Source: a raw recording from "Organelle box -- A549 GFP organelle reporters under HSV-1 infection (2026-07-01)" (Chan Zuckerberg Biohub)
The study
Live A549 human lung adenocarcinoma cells, each well carrying one GFP-tagged organelle marker, are left uninfected or given mCherry-tagged herpes simplex virus 1 (HSV-1) at MOI 3 and imaged on a spinning-disk confocal.

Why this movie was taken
It is one of 16 fields from infected well B4, with GFP-tagged ACTB (actin cytoskeleton); uninfected control fields come from well A4. The collection records organelle markers and cell appearance with and without virus; this field was not chosen for what it shows. Top left: GFP-ACTB, maximum projection that may not span the cells' whole depth. Top right: label-free phase reconstructed from brightfield, one plane. Bottom left: viral mCherry, which fills infected cells, one plane. Bottom right: Hoechst (DNA), one plane. Seven frames, at 0, 3, 6, 9, 12, 15 and 18 h after virus was added; 0.351 µm per pixel. Cells can move, divide or detach unseen between frames. Fluorescence is shown at fixed contrast with gamma 0.7, and the brightest parts can saturate. Bleaching, drift and focus are not corrected. Fields of one well may overlap and are not independent replicates.

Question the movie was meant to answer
Do the actin marker, cell shape, nuclear DNA stain and viral mCherry signal change over 18 h after HSV-1 is added, and if so, how and when?

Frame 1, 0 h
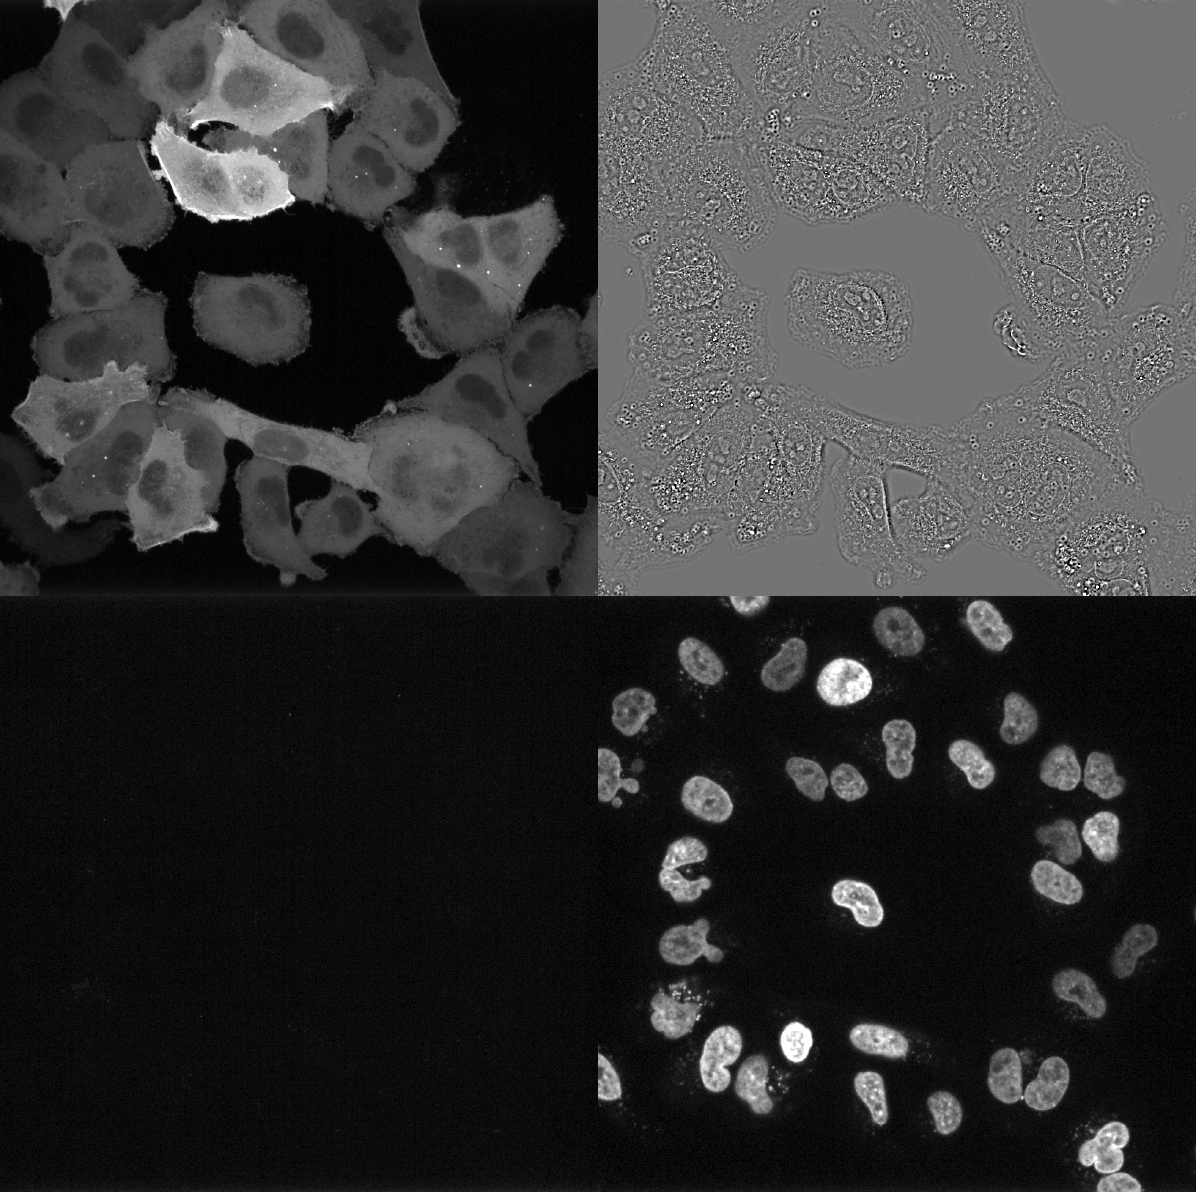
These A549 lung epithelial cells are attached and spread, and at 0 h none shows detectable viral gene expression: the mCherry panel holds only background and faint specks. Silence is expected, because HSV-1 must first fuse with the cell, ride microtubules to a nuclear pore and release its DNA before its genes, and the reporter, can be expressed.

The cells form a loose sheet around a bare gap with one isolated cell inside. Actin normally cycles between soluble monomers and filaments that support the cortex, protrusions and adhesions. GFP-ACTB here is mostly diffuse through the cytoplasm and weaker in nuclei, with enrichment at ruffled, finely spiked free edges, which suggests active protrusion. Brightness differs greatly between neighbours, probably through unequal expression, so each cell is best compared with itself.

Hoechst shows textured interphase chromatin with darker areas that are probably nucleoli. Several nuclei are already lobed or budded, some with small DNA-positive bodies beside them, and a few cells appear binucleate. Such irregularity is common in cancer lines and cannot be credited to infection this early.

The experiment asks whether viral replication, which in other work reorganises the nucleus and pushes host chromatin aside, is accompanied by actin remodelling and cell rounding.

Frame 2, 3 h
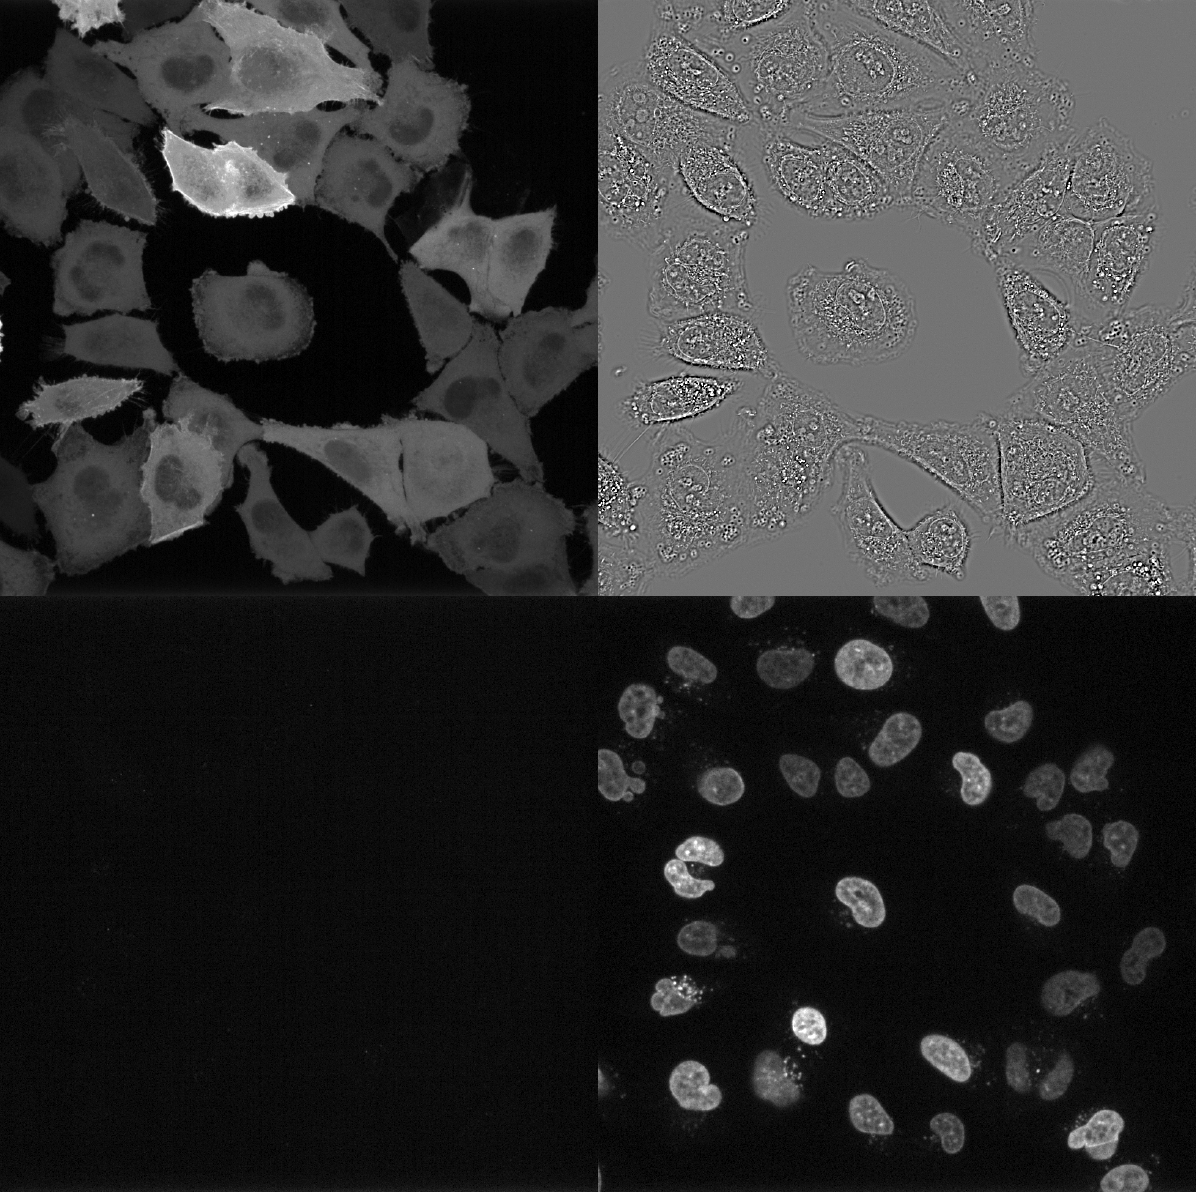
Part of the sheet has contracted before any viral reporter is detectable. Several cells have drawn in their margins, including the now spindle-shaped cell at the lower left and the binucleate cell below the gap. They have steeper, high-contrast edges in phase, and spaces have opened between neighbours. GFP-ACTB-positive spikes fringe some withdrawn edges and are probably retraction fibres, left where adhesions hold while actomyosin pulls the cortex inward. Other cells, including the isolated one, remain spread, so the response is uneven.

The mCherry panel is still at background. The area covered by GFP-ACTB-positive cells falls from about 66% to 61% of the field, whereas in three uninfected control fields it grows over the same 3 h, so ordinary motility is a poor explanation. Early virus signalling could drive the contraction, as could stress from adding the inoculum. In other work, HSV-1 immediate-early genes are active by about this time, but mCherry must also accumulate and mature.

Nuclei are about 40% dimmer with Hoechst, against 3-21% in the controls, so bleaching alone is not enough; dye handling, altered chromatin or thickened cells leaving the focal plane could contribute. Chromatin stays textured, without clear margination.

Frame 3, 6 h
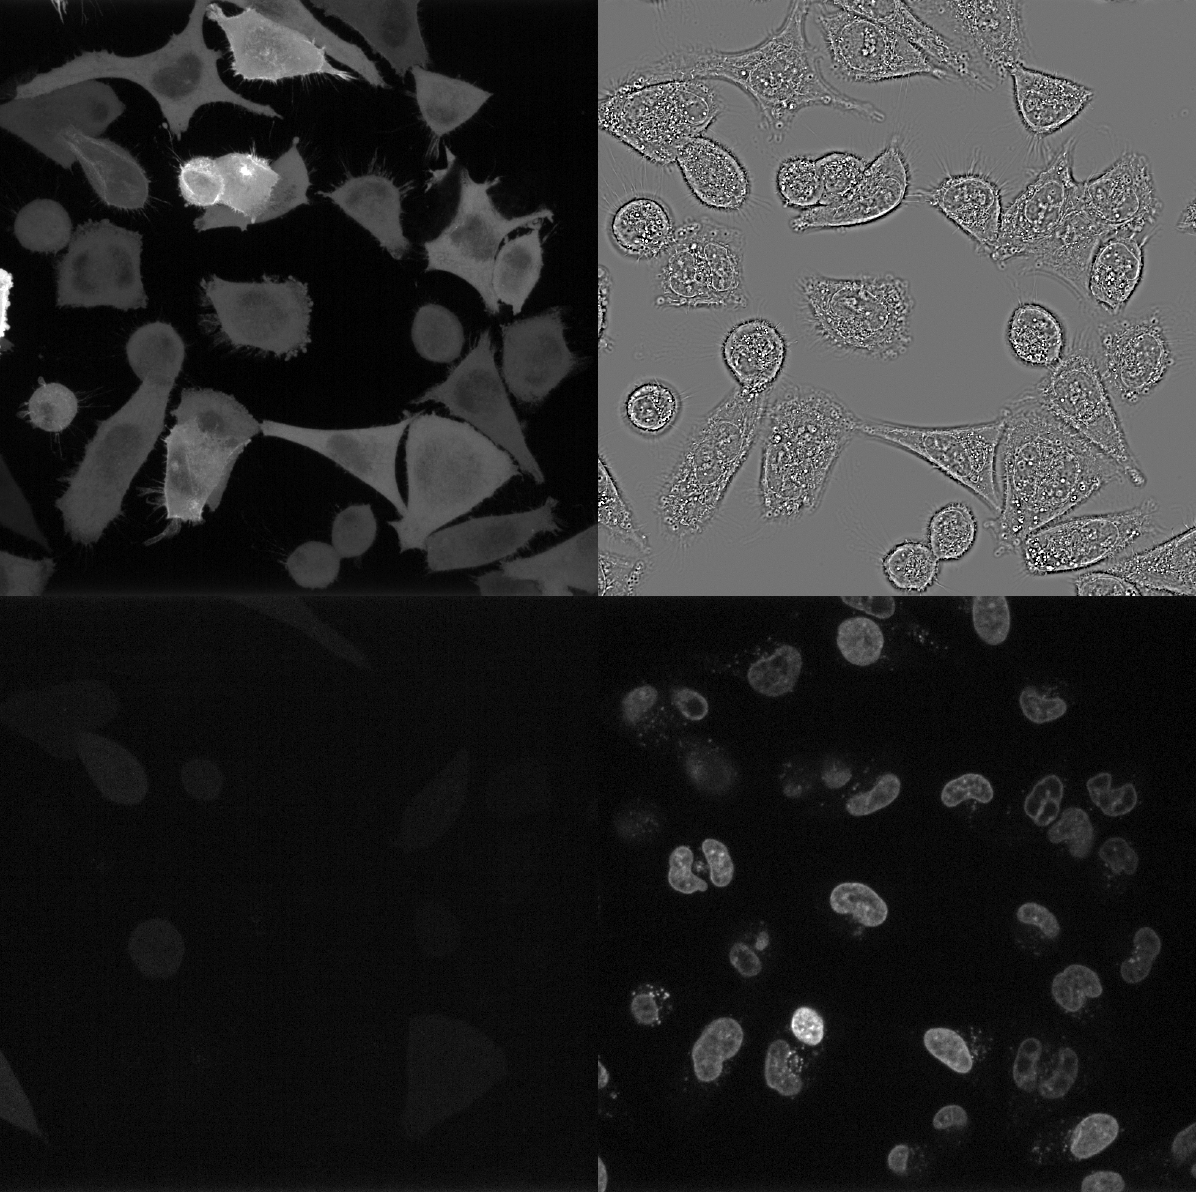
The sheet is breaking apart as viral gene expression becomes detectable. Faint mCherry now fills a subset of cells, strongest in the one at the lower-left edge, showing that the virus has reached their nuclei and its reporter is being made.

Rounding has spread, and the area covered by GFP-ACTB-positive cells has dropped from about 61% to 43% of the field, while uninfected control fields continue to fill in. The spindle cell is now a ball ringed by GFP-ACTB-positive retraction fibres, and the neighbours below the sheet have each rounded up. These were already separate spread cells and show no condensed chromosomes, so mitosis is unlikely. Probably adhesions are weakening while cortical actomyosin keeps pulling. Rounding and reporter are not tightly coupled: the spindle cell and that pair lack clear mCherry, whereas the binucleate cell below the gap is positive yet spread.

Several mCherry-positive cells, including that one and two GFP-ACTB-poor cells in the right-hand cluster, now have nuclei with Hoechst-rich rims and darker interiors. This suggests chromatin margination around expanding viral replication compartments, though no viral DNA marker confirms it. In Vero cells, live imaging showed chromatin moving to the periphery as these compartments merged from about 4 h (PMC6832731).

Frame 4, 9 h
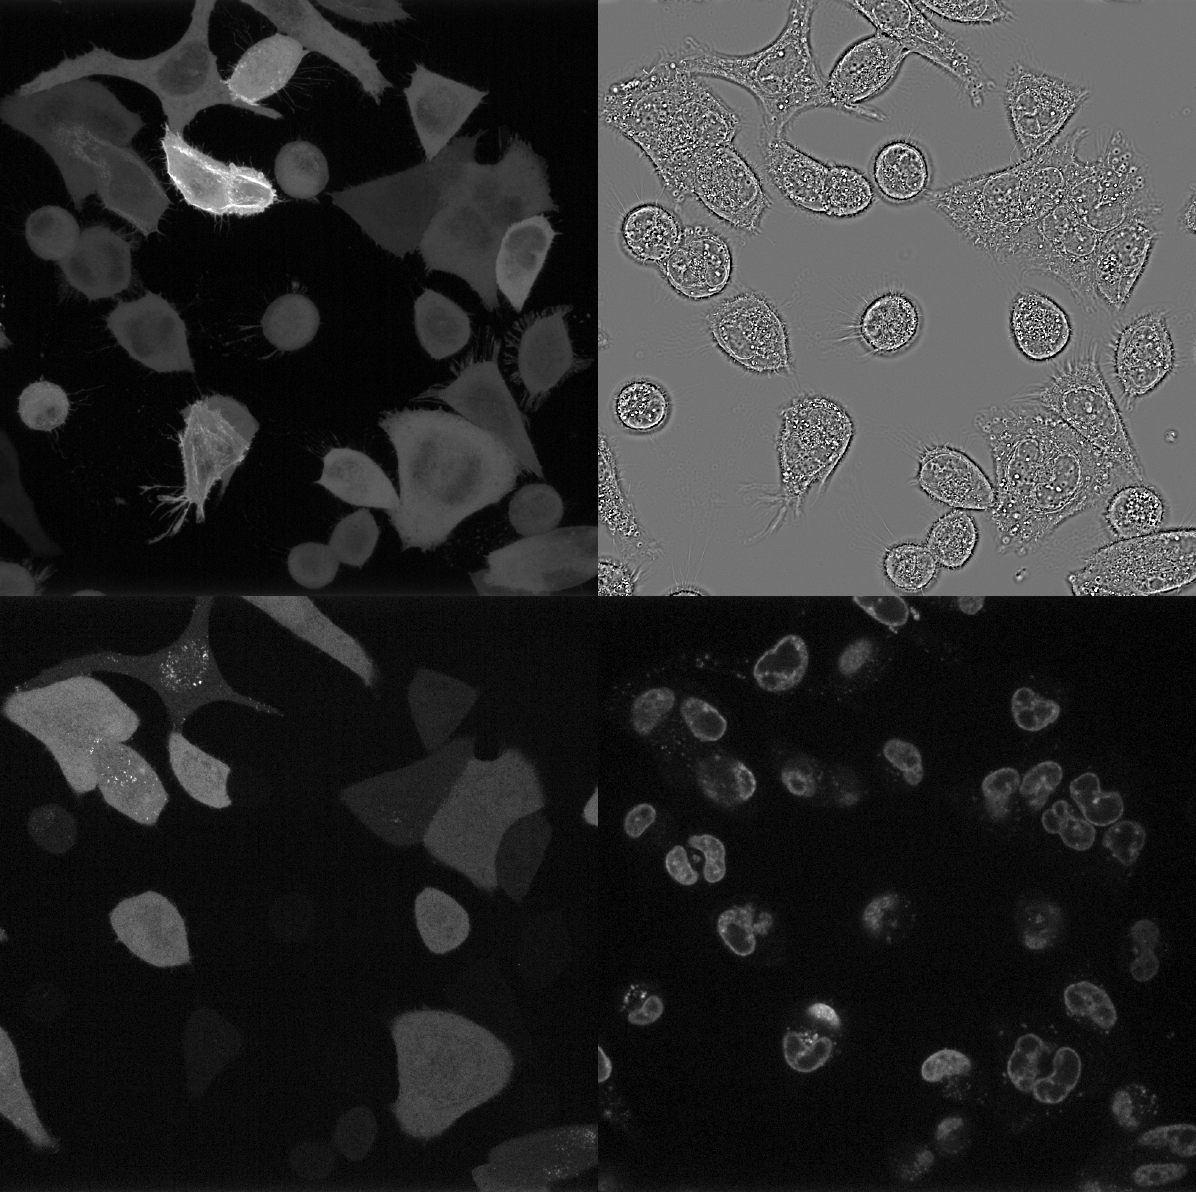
Viral gene expression has risen sharply, and infected neighbours have probably begun to fuse. In the right-hand cluster at 6 h, a strongly GFP-ACTB-positive cell bordered two cells with almost no GFP-ACTB. Now its nucleus shares one flat cell with the notched nucleus of one of them, and GFP-ACTB is intermediate and even across it, less than half the former bright level. mCherry is even there too. An unfused GFP-ACTB-bright neighbour keeps its full brightness behind a sharp border, so bleaching cannot explain the dilution. The adjoining triangular cell also has two nuclei and intermediate GFP-ACTB, suggesting a second fusion. HSV glycoproteins gB, gD and gH/gL can together fuse cells (PMC10892784).

mCherry fills many cells at unequal levels. In the stellate cell its puncta lie inside the nucleus, within the Hoechst rim, so they are probably intranuclear assemblies of reporter or viral protein.

Three reporter-positive cells compact at 6 h appear to have re-spread, yet the isolated cell, with barely detectable mCherry, has shrunk from about 880 to 330 µm² into a ball with retraction fibres. Rounding is therefore partly reversible in individual cells. The elongated cell at lower left is gone, detached or moved. Hoechst-rich rims are clearer, notably in the spread binucleate cell and stellate cell.

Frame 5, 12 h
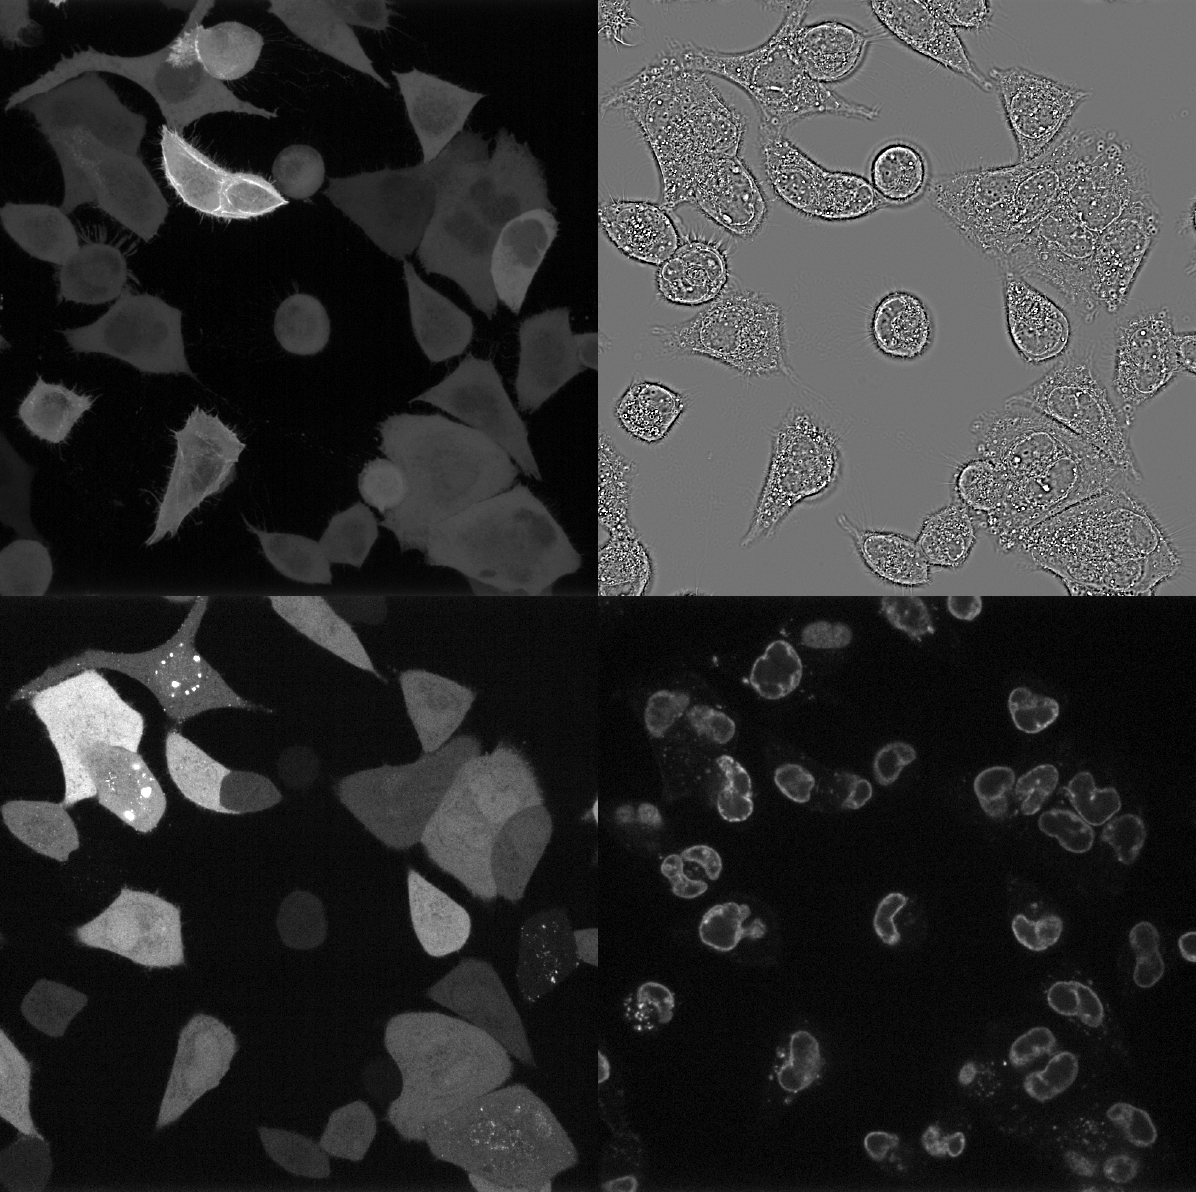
Viral gene expression is now reaching the slower cells, while cell spreading recovers only in part. mCherry has brightened in most cells and appears in several that were reporter-poor at 9 h. The small ball at lower left has re-spread from about 280 to 410 µm² and the pair below the gap has partly re-spread, both as they gained reporter. The isolated cell, still compact, is faintly positive and has mostly lost its retraction fibres. These cells were therefore delayed, not resistant. Conversely, two apparently reporter-poor cells, one beside the stellate cell and one beside the binucleate cell, have newly rounded. Across the field, cell cover rises only from about 39% to 42%, so most of the earlier retraction persists.

In the GFP-ACTB-bright cell left of the gap's base, long retraction fibres have gone and bright bundles have diminished, suggesting actin reorganisation.

mCherry puncta in the nuclei of the stellate cell and its neighbour have become fewer and brighter, with several large bodies against the Hoechst rim. Intranuclear assemblies are probably coalescing. In other HSV-1 strains, badly tagged capsid protein VP26 aggregates in the nucleus (PMC3432071), but this virus's tag is not stated. Hoechst-rich rims are now widespread, and the isolated cell's chromatin forms a crescent, consistent with expanding replication compartments.

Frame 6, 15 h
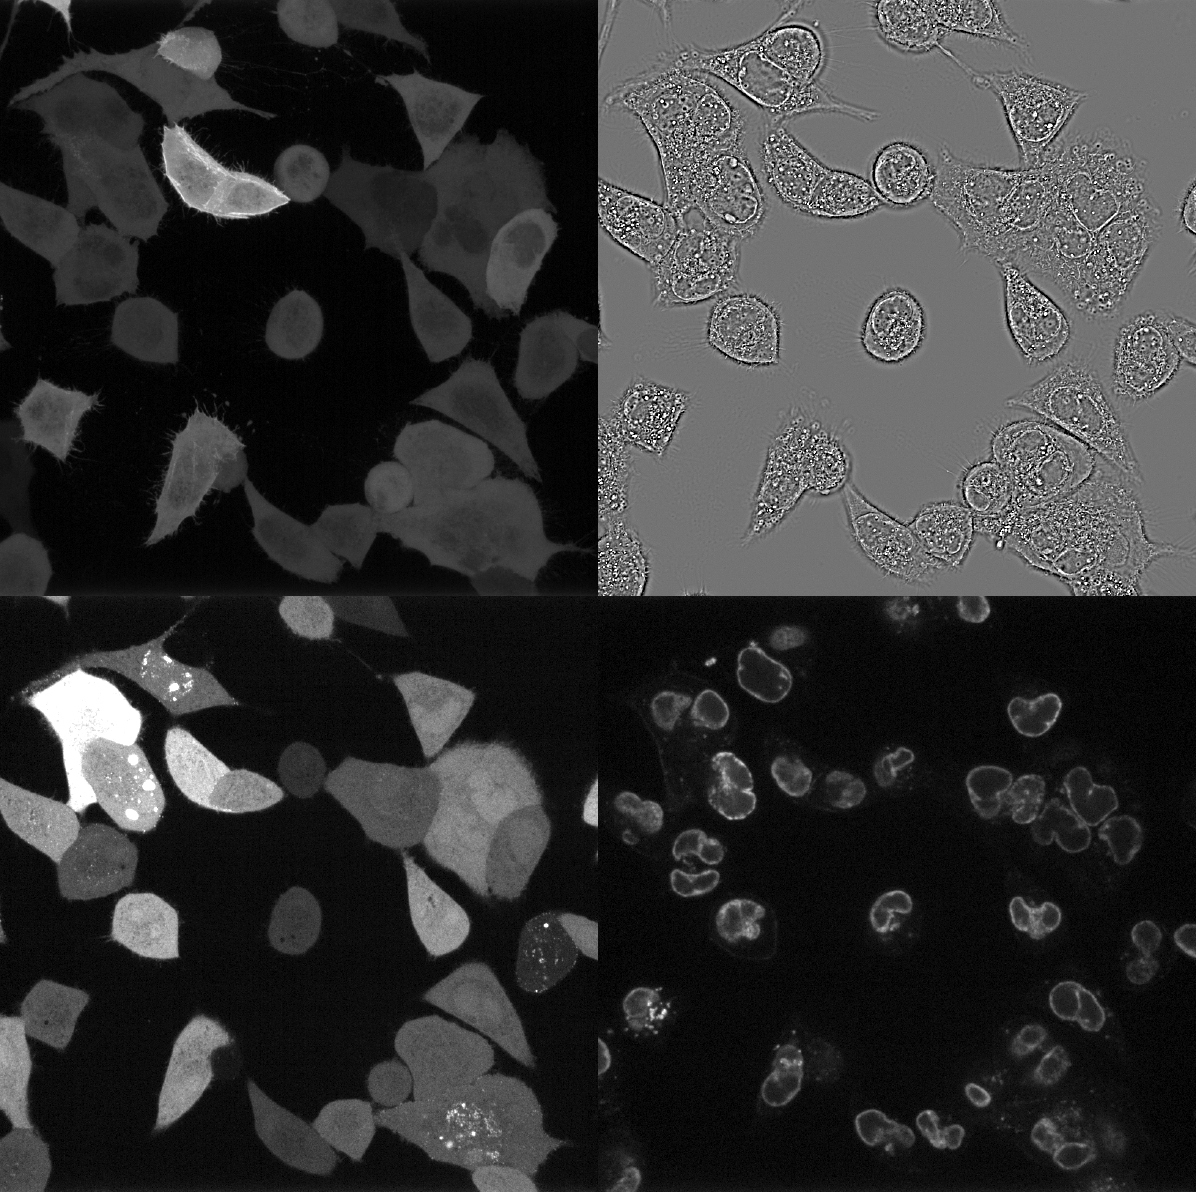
Contraction returns in a few cells already well into viral expression, while slower cells still re-spread. The reporter-poor ball below the left cluster has flattened, lost its retraction fibres and gained mCherry, following the round-then-spread sequence. But the strongly positive polygonal cell just below it, the spread binucleate cell and the elongated cell at the upper edge have each drawn in, the last leaving a thin tether. Gains and losses nearly cancel, and total cell cover stays near 41% of the field. The later contraction may come from weakening adhesions and remodelled cortical actin. These cells keep their mCherry, so their membranes have probably not ruptured.

mCherry has risen further in most cells. In the dimmer member of the GFP-ACTB-bright pair it has more than tripled, to nearly 60% of its partner's level, with a sharp border still between them, as expected of two separate cells at different stages. The bundles that ringed its nucleus have faded, suggesting filament reorganisation, though focus could contribute. The stellate cell's nucleus is now a thin, smooth Hoechst rim around a dark interior that still holds bright mCherry bodies, consistent with further chromatin displacement by replication compartments.

